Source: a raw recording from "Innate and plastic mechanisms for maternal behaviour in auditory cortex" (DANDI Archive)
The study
The authors image calcium in excitatory or inhibitory neurons of the auditory cortex of female mice while playing pure tones, recorded pup distress calls, or calls morphed to be faster or slower. Virgin females can learn to retrieve pups while co-housed with a mother and litter; the study asks how much cortical sensitivity to calls is innate and how experience and oxytocin shape it.

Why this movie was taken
The collection follows co-housed virgins, tested for retrieval every 12 h, at baseline, 24 h before first retrieval, at first retrieval and 24 h after. This is mouse NV25 (C57BL/6), 24 h before first retrieval, during calls with changed inter-syllable intervals. The session name includes 71b, listed as a prototypical call, probably the call morphed. Sound times are not stored. Two-photon imaging in vivo, one grey panel; the calcium indicator (type not recorded) is in inhibitory neurons and brightens as calcium rises with firing. About 0.256 s per frame, 59.14 s, an excerpt (raw frames 328-561 of 1220). Three-frame running mean (0.8 s), slight smoothing, fixed contrast; no motion or bleaching correction. Scale unknown; may be rotated or mirrored.

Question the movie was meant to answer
Do inhibitory neurons change brightness during a session of tempo-morphed calls, which cells, when, and together or separately?

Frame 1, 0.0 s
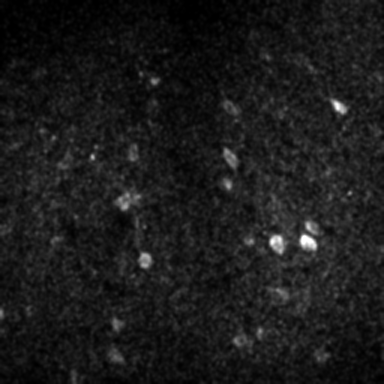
Inhibitory neurons of the auditory cortex are being filmed in an awake-or-anaesthetised state the record does not give, in a virgin female a day before she first retrieves pups. These GABA-releasing cells are a minority scattered among excitatory neurons, which carry no indicator here and fill the dark space between them. Sound reaches the cortex through the thalamus and excites both classes. In other work, inhibitory cells follow closely behind that excitation, limiting its size and duration and so helping to set which call rhythms the cortex prefers. Spikes open voltage-gated calcium channels, and the indicator reports the calcium that enters, lagging and outlasting the firing. Changing the gaps between call syllables probes whether this inhibition is tuned to tempo.

About twenty cell bodies stand out, some round, some spindle-shaped. Several are rings around a dimmer centre, as expected when the indicator is kept out of the nucleus. Three cells are brightest: two in a small cluster, beside a dimmer neighbour almost touching one of them, and an elongated one farther off. They may be firing, but high indicator expression or resting calcium would look the same in one frame. Only rises and falls from each cell's own level will show activity.

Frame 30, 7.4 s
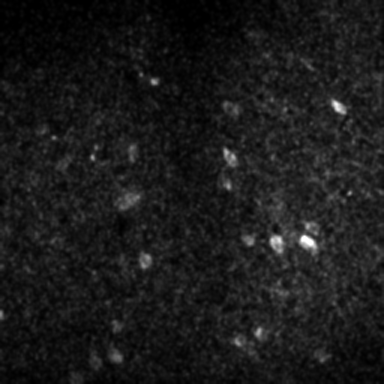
Inhibitory neurons and their neurites probably share at least two brief calcium rises here, while the isolated elongated neuron stays highly active throughout. The first rise peaks at 0.5 to 0.8 s: the dimmer neighbour almost touching one of the bright pair gains over a third, a ringed soma and a closely apposed pair of somata across the field brighten with the neurite haze around them, and all fall back by about 1.5 s. The second peaks near 5.9 s, when a small soma near the lower edge roughly doubles, and a small cell on the far side and a faint soma near that edge climb more steeply. The tissue barely moves, so calcium entry explains these rises better than a change of focus. A call, arousal or spontaneous network activity could drive them; without sound times, none can be chosen.

The elongated cell brightens by about two-thirds within a second, stays high to about 3.6 s, dips at 4.9 s, peaks again at 5.6 s and is falling at 7.4 s. Rises within a second and falls over seconds fit repeated bursts followed by pumping and buffering. Its second peak coincides with the shared rise, so some of its drive is probably common. The bright pair changes proportionally less, which suggests strong expression or sustained calcium.

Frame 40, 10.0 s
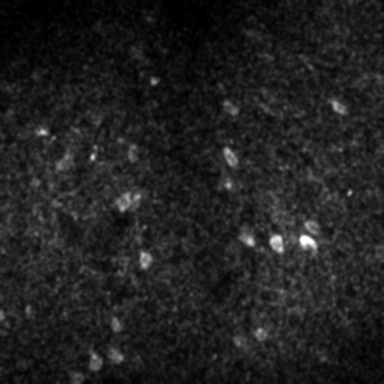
Several inhibitory neurons and the surrounding neurites probably begin another shared calcium rise at the end of this interval. A small cell on the side away from the bright pair is faint at 9.2 s and more than four times brighter at 10.0 s, and a faint soma near the lower edge climbs about threefold. Over the same second the closely apposed somata, a ringed soma and the diffuse haze between them brighten, that haze by about two-fifths; it probably comes from indicator-filled dendrites and axons. The cell flanking the bright pair fades until about 9.2 s, then more than doubles. The tissue hardly moves, so focus cannot easily explain this.

Many of these cells also took part near 5.9 s, as expected if one connected group is recruited repeatedly. The haze on the bright pair's side gains less than half as much, and the pair itself changes little, so the recruitment is uneven. A call could drive this subset, but so could arousal or spontaneous activity.

The isolated elongated cell does not take full part. It falls to about half between 7.4 and 9.0 s and stays dim apart from a slight rise at 10.0 s, as calcium clearance after its long active episode would produce.

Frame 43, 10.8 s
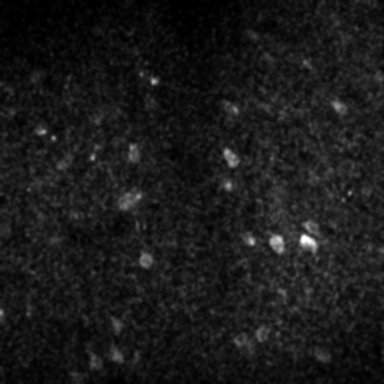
The shared calcium rise peaks and decays here, as expected when a brief volley of firing ends and calcium is pumped out. The haze of neurites on the side away from the bright pair falls back to its earlier level between 10.0 and 10.8 s. The soma near the lower edge halves, the small far cell is strongest at 10.2 s and then falls by two-fifths, and the closely apposed somata, a ringed soma and the flanking cell all dim. The haze returns to baseline before some of these somata do. Fine processes may clear calcium faster than cell bodies because of their larger surface for their volume, or the somata may simply have fired longer.

The cortex still hardly moves, so most of this rise and fall probably reflects calcium. A soma near the apposed pair brightens against the trend, and a few lower cells change outline slightly, so a small drift in depth may be starting. The brightest pair stays high and does not follow the decay. The group recruited here therefore leaves out some of the brightest inhibitory cells, though a high resting signal could mask a small response in them.

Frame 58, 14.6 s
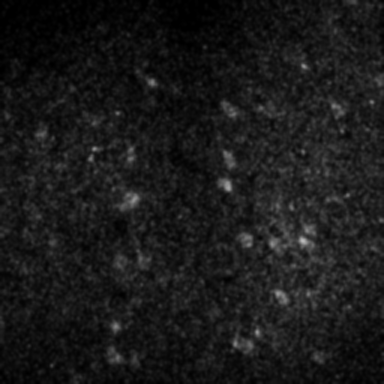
The cortex begins to move in this interval, and an abrupt shift at its end probably changes which part of each inhibitory neuron is imaged. The tissue first slips sideways from about 11.5 s, by up to roughly a tenth of a soma's width, and then shifts more sharply after 13.8 s. The brighter of the pair stays largely high to 13.8 s while the other declines gradually, still without a clear transient. By 14.6 s both have dimmed to less than half and become patchy. Synchronised calcium clearance could cause dimming, but it would not also bring out a soma below the pair, turn the flanking cell from a faint spot into a rounded body, and reveal a second faint soma beside a ringed one. The animal probably moved; the record cannot say whether a call triggered it.

The small far cell brightens once more near 11.8 s, fades and then returns blurred at 14.6 s. The first of these could be a further small calcium rise, but the movement has started by then, so it is weaker evidence than the rise at 10.0 s. A faint, large ring beside the pair may be a soma with a dark nucleus, or inhibitory terminals around an unlabelled excitatory cell.

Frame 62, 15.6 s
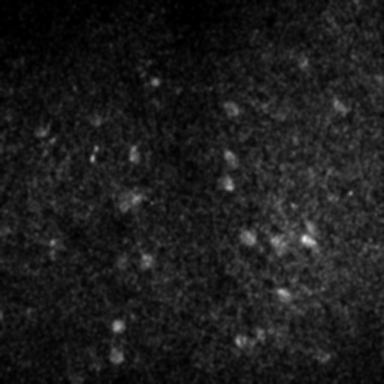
The inhibitory neurons are probably still moving through the imaging plane as the cortex settles, and they show no clear common firing response. Several outlines change within the same second. Near the lower edge, one soma becomes rounder as the faint profile beside it disappears. A large soma across the field from the bright cluster becomes more diffuse, mainly after 15.1 s, without losing brightness. A shared wave of inhibition would not be expected to change outlines this way.

The compact round soma just above that rounded one behaves differently: it brightens steadily by almost four-fifths from 14.6 to 15.6 s. It may be beginning to fire, since it exceeds its own level in the earlier still seconds, when it sat low and flat. However, the plane is shifting, so a better-centred section cannot be excluded.

One cell of the bright pair becomes compact and brighter by 15.6 s, while the other stays patchy. A burst in the first cell is possible, but its changing outline makes a new section through the soma at least as likely. The faint large ring breaks up by 15.1 s, so it may have been a chance alignment of neurites; it no longer supports either of my earlier identifications.

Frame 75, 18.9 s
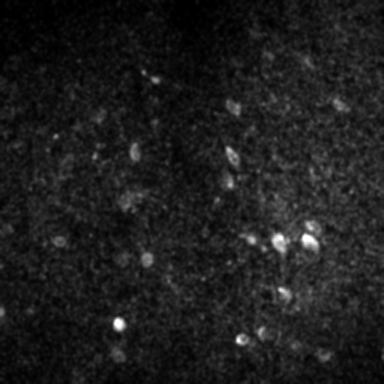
Two inhibitory neurons near the lower edge probably fire in this interval while the cortex drifts back toward its earlier depth. A ringed soma on the bright pair's side more than doubles, peaking at 17.7 s, then falls by about a quarter by 18.4 s with its ring still open around the nucleus. The compact round soma, far from it, nearly doubles by 16.9 s, dips at about 18.0 s and is brightest at 18.9 s. Both exceed anything they showed while the tissue was still, so refocusing alone explains them poorly. Their rises overlap, but only the compact cell recovers by 18.9 s, so later drive probably separates.

The bright pair's recovery is harder to read. The cell that had become patchy refills by 17.4 s, and both are strongest and sharpest at 18.9 s. Over the same seconds their almost-touching neighbour resolves into a ring and the flanking cell shrinks from a rounded body to a spot, as a returning plane would produce. This supports reading the dimming at 14.6 s as movement. By 18.9 s, however, the neurite haze around the pair is also rising, so a shared calcium rise may be starting.

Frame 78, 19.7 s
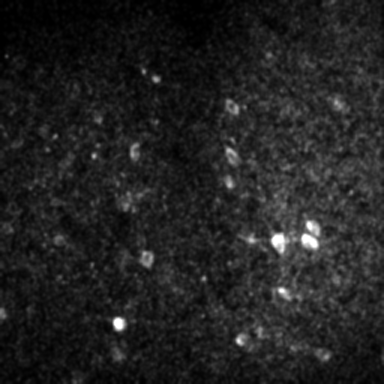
Many inhibitory neurons and the neurites around the bright pair probably share a calcium rise here, far broader than the activity of single cells before it. From 18.9 to 19.7 s the neighbour almost touching one of the pair brightens by about three-quarters, one of the pair by over a fifth, and a ringed soma toward the far side by nearly a third. The neurite haze on the pair's side gains almost a quarter. Rises in this many cells within a second point to common excitatory drive or a change in arousal, though without sound times a call cannot be credited.

The cortex still moves slightly, so some change is optical. The neighbour's ring fills in until its dark nucleus is almost gone, which a section passing above or below the nucleus could explain. A lower ring loses its closed outline, and the flanking cell shrinks to a small body with thin processes, probably dendrites. Movement alone, however, would be expected to dim some somata while it favoured others, and here gains predominate.

The compact soma near the lower edge also brightens a little further. It may be joining the shared rise or continuing its own firing; it is already so bright that further change is hard to see.

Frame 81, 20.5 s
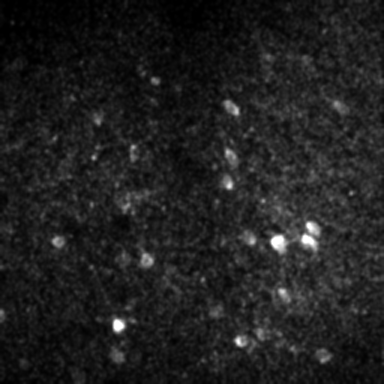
The shared calcium rise reaches its peak in the inhibitory neurons around the bright pair and in several far from it. The almost-touching neighbour is strongest at about 20.2 s, one of the pair is still climbing at 20.5 s, and a ringed soma above the elongated ring gains about a quarter. A round soma across the field from the pair more than doubles into a clear ring. The neurite haze peaks slightly earlier, at about 20.0 s, and is already falling by 20.5 s. Haze that leads the somata would fit synaptic input and local axon activity driving cells whose somatic calcium builds up and clears more slowly.

Small movements continue. The flanking cell goes from a spot with a thin process to a rounded, dimmer body, one of the pair loses its tapered lower end, perhaps the base of a dendrite, and a four-sided ring across the field breaks up. The round soma's arrival may be partly such a focal change. But outlines across the field mostly match those in still periods, so the simultaneous rise is hard to assign to movement. The compact soma is at its brightest near 20.0 s, together with the others, which supports some common drive to it.

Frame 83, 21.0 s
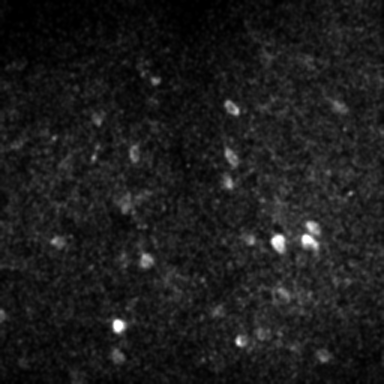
The shared calcium rise begins to decay, and the neurites fall earlier and more steeply than most somata. Between 20.5 and 21.0 s the haze around the bright pair drops by nearly a fifth, the almost-touching neighbour dims by about a sixth, and the soma below the pair fades by a third to a faint outline. One of the pair peaks only at 20.7 s, and the ringed soma above the elongated ring stays near its maximum. Calcium may clear faster from thin processes, with their larger surface for their volume, than from cell bodies; later somatic firing would give the same order.

The round soma across the field dims by about a quarter within the half second, in step with the others, so part of its rise was probably firing, though a change of focus may add to it. Some movement persists: the flanking cell dims and shrinks, a four-sided ring across the field closes again, and a thin process between the bright pair, probably a dendrite or axon, is visible until 20.7 s and nearly gone by 21.0 s. The compact soma near the lower edge has not begun to fall, so its calcium outlasts that of its neighbours or it is still firing.

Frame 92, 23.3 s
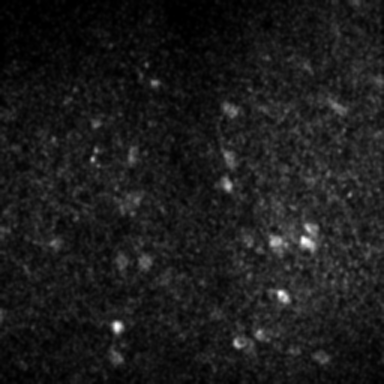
The inhibitory neurons complete the decay of their shared calcium rise, and then one of them, the soma below the bright pair, brightens on its own. By about 22.0 s the almost-touching neighbour, one of the pair and the compact round soma have each lost roughly a third of their brightness since 21.0 s, and the neurite haze is back near its level before the rise. A coordinated fall over one to two seconds fits calcium clearance after common drive ends.

The soma below the pair stays faint through 22.3 s, then more than doubles between 22.5 and 23.3 s. That speed fits spike-driven calcium entry, and the other cells do not join it. However, the cortex slips again in that same second: one of the pair dims and becomes ragged, the flanking cell becomes faint, and the faint second soma that emerged beside a ringed one at 14.6 s reappears. This soma also emerged with movement at 14.6 s, though less brightly. It is therefore a weaker activity candidate than the isolated elongated cell or the lower ringed soma, which changed without such a coincidence or exceeded their still-plane levels. A decay while its outline holds would strengthen its case.

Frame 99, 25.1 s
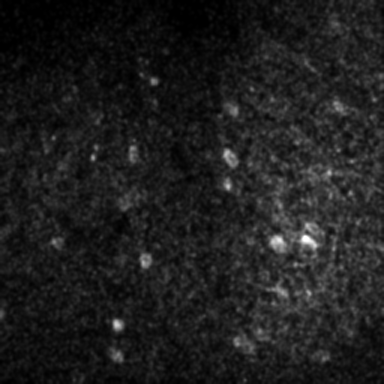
The soma below the bright pair fails the test set for it, so at least its disappearance reflects a depth shift more than calcium clearance. It is brightest at 23.8 s, then fades sharply between 24.1 and 24.6 s, losing its rounded outline and leaving a thin side process. Calcium clearance should dim a soma without taking away its shape. Some real calcium rise before that remains possible, since it became about twice as bright here as when movement exposed it at 14.6 s.

The cortex probably moves at that same moment. One of the bright pair refills and becomes compact, the almost-touching neighbour opens into a ring, and two other somata sharpen into rings while a faint one beside one of them disappears. The compact round soma dims further, as it has since 21 s, which fits continued clearance after its earlier firing.

The neurites around the pair brighten from 24.6 to 25.1 s by about a third, with fine processes becoming distinct. The elongated ring roughly doubles alongside them, though it is also coming into focus. Shared input could raise calcium in dendrites, axons and this cell, but fresh neurites entering the plane are at least as likely, and the somata show no general rise.

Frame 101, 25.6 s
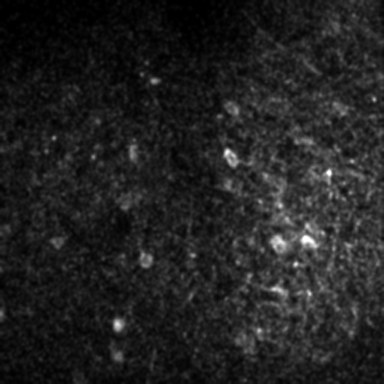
The fine dendrites and axons around the bright pair keep brightening, probably in part from shared synaptic input or activity in local axons. The haze strengthens steadily from 25.1 to 25.6 s, to nearly three-fifths above its level at 24.6 s, while the haze on the other side of the field hardly changes. Within it, small bright points, probably varicosities or neurites cut end-on, stand out. One inhibitory soma, the elongated ring, brightens by over a quarter with it and keeps its ring, so the haze is not quite alone; the pair and the compact soma show little change.

The confinement to one side argues against a general change in the light. Depth is still changing, however. One of the bright pair opens from a filled body into a ring around its nucleus, the almost-touching neighbour loses its ring, and the small soma beside the elongated ring spreads and dims. The elongated ring also sharpens and gains a fine side process. New neurites entering the plane could therefore produce part of the same haze, and the match of somatic outlines with earlier frames is poor at this moment. If the haze fades while these outlines hold, calcium becomes the better explanation.

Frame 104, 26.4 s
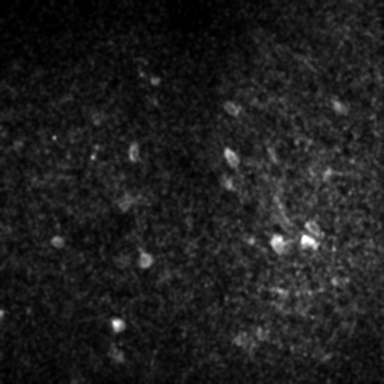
The neurites around the bright pair lose brightness together with the elongated ring, as falling calcium would produce, but the cortex is also returning toward its earlier depth. The haze falls by nearly a fifth from 25.6 to 26.4 s and the elongated ring by about as much. The outlines do not hold as my test required: the bright pair's ring fills in again, the almost-touching neighbour regains its ring, and the elongated ring loses its new side process, largely reversing the changes at 25.6 s. Calcium and focus therefore remain mixed.

Some neurites move against the general dimming: a long, oblique process, probably a dendrite or axon, emerges above the pair while bright points nearby fade or vanish. Across the field, one soma rounds up and another becomes a clearer ring. The compact soma near the lower edge brightens by about a quarter, and the neighbour and one of the pair gain more modestly. A returning plane explains the reshaped cells best; the compact soma keeps its outline, so it may be firing again. I keep shared input to the neurites as a reasonable possibility, neither proved nor excluded here.

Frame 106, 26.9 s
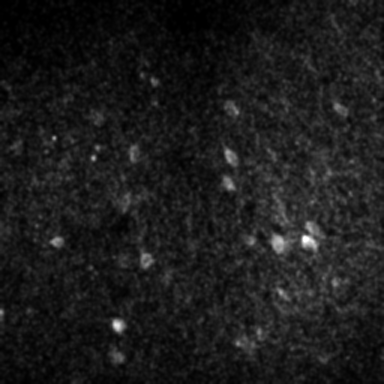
The compact round soma near the lower edge probably reaches a small peak of its own while the cortex settles back to its usual depth. It brightens to about 26.6 s, roughly a third above its level a second earlier, and has begun to dim by 26.9 s, keeping its round outline. A signal that rises and falls like this, after being low for the first 13 s and highest near 20 s, is better explained by changing calcium than by strong expression.

Most other changes fit a returning plane. Outlines across the field now resemble those of still periods more than they did at 25.6 s. The flanking cell spreads from a spot into a dimmer, rounded body, the almost-touching neighbour's ring fills in, one of the bright pair dims into a smooth oval and largely loses its side process, and the small soma beside the elongated ring regains a compact outline. Calcium clearance could dim the pair, but would not reshape these cells.

The neurite haze keeps fading, and a row of bright points below the pair disappears, leaving a short oblique profile, perhaps the edge of a soma or a dendrite. Falling calcium and neurites leaving the plane may both contribute. The somata show no clear common firing response.

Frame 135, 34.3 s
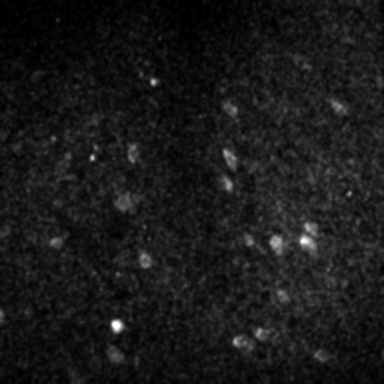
Several inhibitory neurons probably share a calcium rise near 31 s, within a limited group. Between 30.0 and 31.2 s one of the bright pair, the compact round soma, the elongated ring and a lower ringed soma all brighten, by about two-fifths to more than double, while the other of the pair and the neurite haze gain less. The flanking cell and a soma across the field, both dim by 28.2 s, stay low through most of this step, so a returning plane explains it less well. A small slip at 30.0 s just before may exaggerate the rise, and one of the pair also broadens, so a new section could contribute.

The cells then separate. The rounder cell of the pair falls by over a quarter between 31.2 and 32.5 s, a pace that fits calcium clearance. The compact soma does not follow: it dips at 28.9 s, climbs by 31.0 s and is still rising at 34.0 s with its round outline unchanged. It therefore probably keeps firing after the shared drive ends.

Around 33.8 s the tissue slips again briefly. The pair dims further, the flanking cell and the far soma have returned, and cells toward the lower edge sharpen, so that last dimming is mostly movement.

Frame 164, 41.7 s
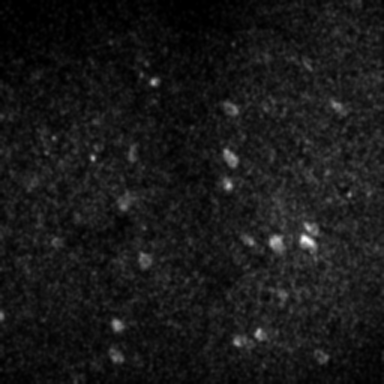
Two inhibitory neurons near the lower edge probably fire in overlapping episodes while the bright pair stays high. One is the compact round soma; the other is a small soma beside the lower ringed cell, a different cell from the soma below the pair seen at 23.3 s. Both are dim at 35.3 to 35.6 s and bright by 36.9 s, the small one more than tripling. The small soma is strongest at about 38.8 s. The compact one instead dips at 39.2 s, recovers by 39.7 s while the small one is already falling, and then sinks to less than half by 41.5 s. Spike-driven calcium entry and clearance fit these seconds-long changes, and the different peaks suggest partly separate firing on top of some common drive.

The cortex is much stiller than before, with only small shifts: one of the bright pair opens into a small ring at 40.5 s, and a faint soma across the field comes and goes. The ringed cell almost touching the small soma hardly changes, so a depth shift explains these rises poorly. They are among the best activity candidates so far, with the elongated cell of the first seconds. Any link to call tempo remains untestable.

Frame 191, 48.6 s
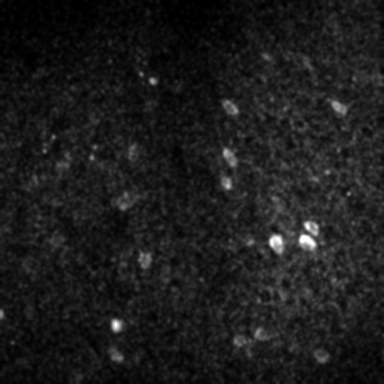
One inhibitory neuron, the small soma beside the lower ringed cell, probably fires a burst, giving the clearest calcium transient so far. It more than doubles between 41.7 and 42.8 s, is strongest around 44.0 s, then fades over several seconds to less than a third of its peak by 48.4 s. This fast rise and slower fall fits spike-driven calcium entry followed by clearance. The ringed cell right beside it shows no matching flash and the tissue is nearly still, so focus explains it poorly.

The compact round soma doubles at the same onset, then pulses: it falls by 44.5 s, recovers at 45.6 s, falls at 46.6 s and is high again by 47.6 s, while the small soma goes on fading. Shared input may have started both, but their later firing probably separates. Across the field, a round soma roughly doubles from 44.8 to 45.6 s, dips and peaks again at 47.4 s. It has come and gone with movement before, but little movement is evident now, so firing is plausible.

From 47.4 to 48.6 s one of the bright pair, the almost-touching neighbour and the nearby neurite haze brighten together, the neighbour by about half. Outlines stay close to those just before, which favours common drive over a depth shift.

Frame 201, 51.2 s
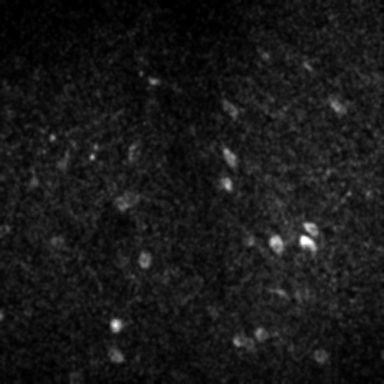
The bright pair's neighbour and the surrounding neurites probably lose calcium after the shared rise that ended the last interval, which makes that rise more likely to have been real activity. The haze is strongest at 48.6 s and the rise continues in the neighbour to 49.2 s; by 50.2 s the haze has weakened, the neighbour has lost about a quarter of its brightness, and the rounder cell of the pair has fallen by a similar amount. Clearance over one to two seconds would look like this. Outlines match well throughout, so the tissue is among its stillest here, although the flanking cell spreads briefly at 49.2 to 49.4 s.

A second, weaker rise follows. Near 50.7 s the compact round soma gains about half, and the rounder cell of the pair and the small soma beside the lower ringed cell brighten with it. All three have dropped clearly by 51.2 s. The compact soma fell with the pair's group by 49.9 s and rises with it again, so its calcium does partly follow that group here, unlike in its separate pulses before.

By 51.2 s an oblique neurite appears below the pair and a faint soma appears beside a lower cell, so a slight change of depth may add to the last dimming.

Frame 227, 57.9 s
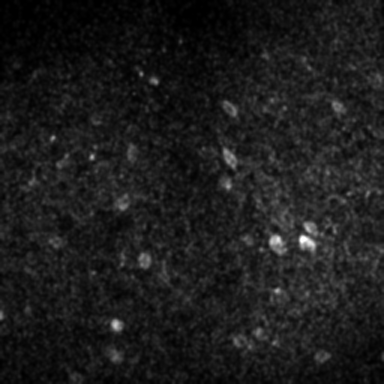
The compact round soma probably fires one more separate burst, and the inhibitory neurons otherwise share no rise until the last second. It is low at 51.7 s, climbs by over four-fifths to a peak at 53.2 s, and is back near its starting level by 55.0 s, keeping its outline. The bright pair does not follow, and the tissue is nearly still, so this rise and decay fit spike-driven calcium in that cell alone.

Across the field, one faint soma is most distinct from 53.5 to 55.6 s and then fades, while a ringed soma nearby dims after 51.2 s and regains a clear outline by 57.9 s. Separate firing or small shifts in depth could explain such opposite changes.

The small soma beside the elongated ring dims, most clearly after 56.3 s, as falling calcium could make it, but it also spreads as the elongated ring opens. The neurite haze strengthens from 56.8 to 57.9 s, by about a tenth on both sides of the field, possibly from synaptic input or local axon activity. New curved processes appear beside the pair, so neurites entering the plane may contribute. The oblique profile below the pair is replaced by a bright point over a faint rounded outline, which slightly favours a soma edge over a dendrite.

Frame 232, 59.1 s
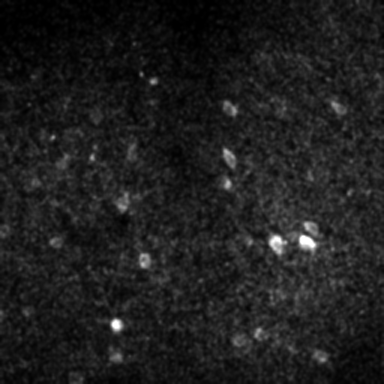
Inhibitory neurons on both sides of the field probably share a calcium rise as the excerpt ends. From 57.9 to 59.1 s both cells of the bright pair brighten, by about a third to a half, and so do the closely apposed somata, a ringed soma across the field, a lower soma and the ringed cell above the elongated ring. Their almost-touching neighbour joins until about 58.6 s and then dips. The compact round soma gains most, by over two-thirds, with its small, round outline unchanged. The neurite haze away from the pair rises by over a tenth, while that beside the pair changes little. Common excitatory drive or arousal could do this; a call cannot be identified.

Some change of depth probably contributes. The flanking cell contracts to a spot, the curved neurites beside the pair vanish by 58.6 s, and one of the pair shows a small ring and side process. Yet the tissue hardly slips sideways, and gains in so many cells at once favour calcium.

No decay is recorded to test the rise. Overall, inhibitory neurons here probably fire both in partly separate episodes and in occasional shared rises, with that near 20 s the broadest; without sound times, none can be tied to call tempo.

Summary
In auditory cortex, inhibitory neurons receive sound-driven excitation and release GABA. In other work this limits the size and duration of excitation and shapes which call rhythms the cortex prefers. Here the indicator reports their spike-driven calcium.

For the first 11 s the tissue is nearly still, and groups of cells and neurites rise together at 0.5 to 0.8, 5.9 and 10.0 s. The isolated elongated neuron is active over about 0 to 8 s, with two peaks, then stays low. The cortex moves from about 11.5 to 25 s, most abruptly near 14.6 s; the elongated shapes that come and go then, including the soma below the bright pair at 23.3 s, are partly or mostly movement. Outlines have recovered by about 19 s, when the broadest shared rise occurs: about two-thirds of the measured somata are raised together, peaking near 20 s and decaying by 22 s.

Single cells stand out too. A lower ringed soma peaks at 17.7 s. A small soma beside it, not the soma below the pair, fires twice, peaking near 38.8 and 44.0 s. The compact round soma, low at first, pulses repeatedly from about 16 s onward. Weaker shared rises follow near 31, 49 and 59 s.

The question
Inhibitory neurons do change calcium, both together and separately. Shared rises are strongest near 20 s and best free of movement at 0.5 to 0.8 and 10.0 s. Separate activity is clearest in the isolated elongated neuron (0 to 8 s), in the small lower soma (41.7 to 48.4 s), which gives the best rise and decay, and in the compact soma (51.7 to 55.0 s). Comparing 0.0 and 59.1 s helps, because outlines match: the compact soma is dim at first and very bright at the end, while the elongated neuron does the reverse. Without sound times, no change can be assigned to calls or tempo, and the unlabelled excitatory cells remain unseen.

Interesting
1. The compact soma sits low and flat until about 14 s, then runs at roughly three times that level with pulses every few seconds to the end. Arousal, movement or repeated sound could recruit it. Its first rise overlaps the movement, but it keeps pulsing while the tissue is still. Confidence is high for a calcium change, low for the cause. Pupil tracking and silent trials would test it.

2. The neurites on the two sides of the field, separated by a dark strip, probably a vessel's shadow, flare differently. The side away from the pair leads at 0.5, 5.9 and 10.0 s; the pair's side leads at 20.0 and 25.6 s. In another recording of this field, haze on either side also surges by a third to a half without an evident change of plane, so real activity is likely, though the plane was changing at 25.6 s here. Inputs from different sources or local axon territories could divide the field. Confidence is moderate for the difference, low for the cause. Tone mapping and sound logs would test it.

3. The largest shared rise comes during the period of movement. Movement engages a disinhibitory circuit in auditory cortex (PMC6751373), so the animal's action might drive this rise. But the first three rises came with still tissue, so movement is not required. Confidence is low. Body video and a calcium-insensitive co-label would separate movement, firing and focus.

